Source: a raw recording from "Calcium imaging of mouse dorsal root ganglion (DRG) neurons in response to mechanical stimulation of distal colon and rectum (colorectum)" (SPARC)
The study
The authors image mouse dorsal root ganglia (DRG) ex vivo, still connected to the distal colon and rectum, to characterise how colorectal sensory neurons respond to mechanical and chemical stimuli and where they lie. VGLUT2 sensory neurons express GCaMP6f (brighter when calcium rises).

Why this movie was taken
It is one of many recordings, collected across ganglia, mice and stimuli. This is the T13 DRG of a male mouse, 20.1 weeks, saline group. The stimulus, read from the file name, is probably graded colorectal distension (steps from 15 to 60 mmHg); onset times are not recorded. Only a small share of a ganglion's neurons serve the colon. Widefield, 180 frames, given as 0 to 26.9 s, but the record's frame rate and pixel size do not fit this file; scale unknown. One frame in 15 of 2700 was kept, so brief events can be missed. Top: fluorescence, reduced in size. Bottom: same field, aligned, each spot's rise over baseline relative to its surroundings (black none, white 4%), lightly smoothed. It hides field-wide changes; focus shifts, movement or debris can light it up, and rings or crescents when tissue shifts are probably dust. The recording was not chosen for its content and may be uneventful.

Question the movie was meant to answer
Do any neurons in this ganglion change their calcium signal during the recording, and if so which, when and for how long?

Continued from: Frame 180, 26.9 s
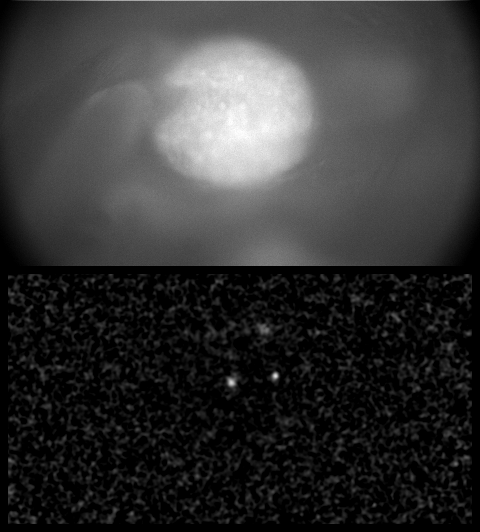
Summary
This T13 ganglion houses sensory neurons whose somata take up calcium when spikes invade them; GCaMP6f brightens, then dims as calcium is cleared. Scattered neurons were active at different labelled times. The first began with raised calcium and cleared it over 3 to 4 s. The second rose from about 3 s, peaked at 4.2 to 5.3 s, was topped up at 7.2 s, and reloaded from about 26.3 s. Its neighbour, the third, fired twice, at 8.9 and 9.6 s. The fourth, probably deeper, made small loads from about 9 s and a fluctuating plateau from 14 s. A neuron at the right edge flashed three times. A late neuron in mid-ganglion loaded calcium from 24.5 s to the end.

The brightest soma is also a responder. It began saturated, which makes its signal look like a ring, faded from about 8 s, refilled at 9.6, 14.0 and 18.5 s, and had almost merged with its surroundings by 26.9 s. Neighbouring cells neither dimmed nor lost sharpness with it.

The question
Yes, at least eight neurons change their calcium signal. The firmest are the first (0.0 to about 3.5 s), second (3 to 8.5 s, and 26.3 s to the end), third (8.6 to about 11 s), fourth (clear from 14.0 s to the end, with weaker rises from about 9 s), late neuron (24.5 s to the end) and brightest soma (high from the start, abrupt refills at 14.0 and 18.5 s lasting about 1.5 to 2 s, a smaller one at 9.6 s). The right-edge neuron is weaker but repeats in one place (5.0 to 5.6, 16.8 to 18.0 and 20.6 to 21.8 s). A lower-central spot (about 6 to 10 s and 20 to 24 s) is probably the eighth, less certain because slow drift could add to it. The spot below the brightest soma and the upper-left patch stay unresolved. Sparse sampling could miss brief events, the labelled times depend on an uncertain frame rate, and no stimulus times link these responses to distension. Earlier work with this type of preparation used 5-second pressure steps, with low-threshold afferents responding at every step (PMC6513768); no neuron here shows four evenly spaced responses, but that does not rule distension out.

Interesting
1. The fourth neuron held a fluctuating plateau while others made shorter transients. It may be a slowly adapting afferent or a spontaneous firer. I am fairly sure of the plateau and unsure of the cause. Pressure-timed repeats would help, as would block of the nerve between gut and ganglion; in inflamed mice, lidocaine on the nerve silenced spontaneous calcium activity in the L4 ganglion (PMC11017743).

2. The brightest soma was probably heavily loaded before recording began and cleared calcium over most of the movie, interrupted by bursts. I am confident of the refills and less so of the early plateau, because saturation hides how high it was and whether it varied. Lower exposure would show this; a dye test of membrane integrity would tell a very active neuron from a damaged one losing calcium control.

3. Some rises share a sampled frame: the brightest soma with the third and probably the fourth neuron at 9.6 s, and with the fourth at 14.0 s. At 18.5 s it rose without them. This could be partly shared drive, such as gut movement, or coincidence. The timing is real at this sampling; the cause is a guess. The full-rate frames and a pressure record would show the order of firing and whether it repeats.

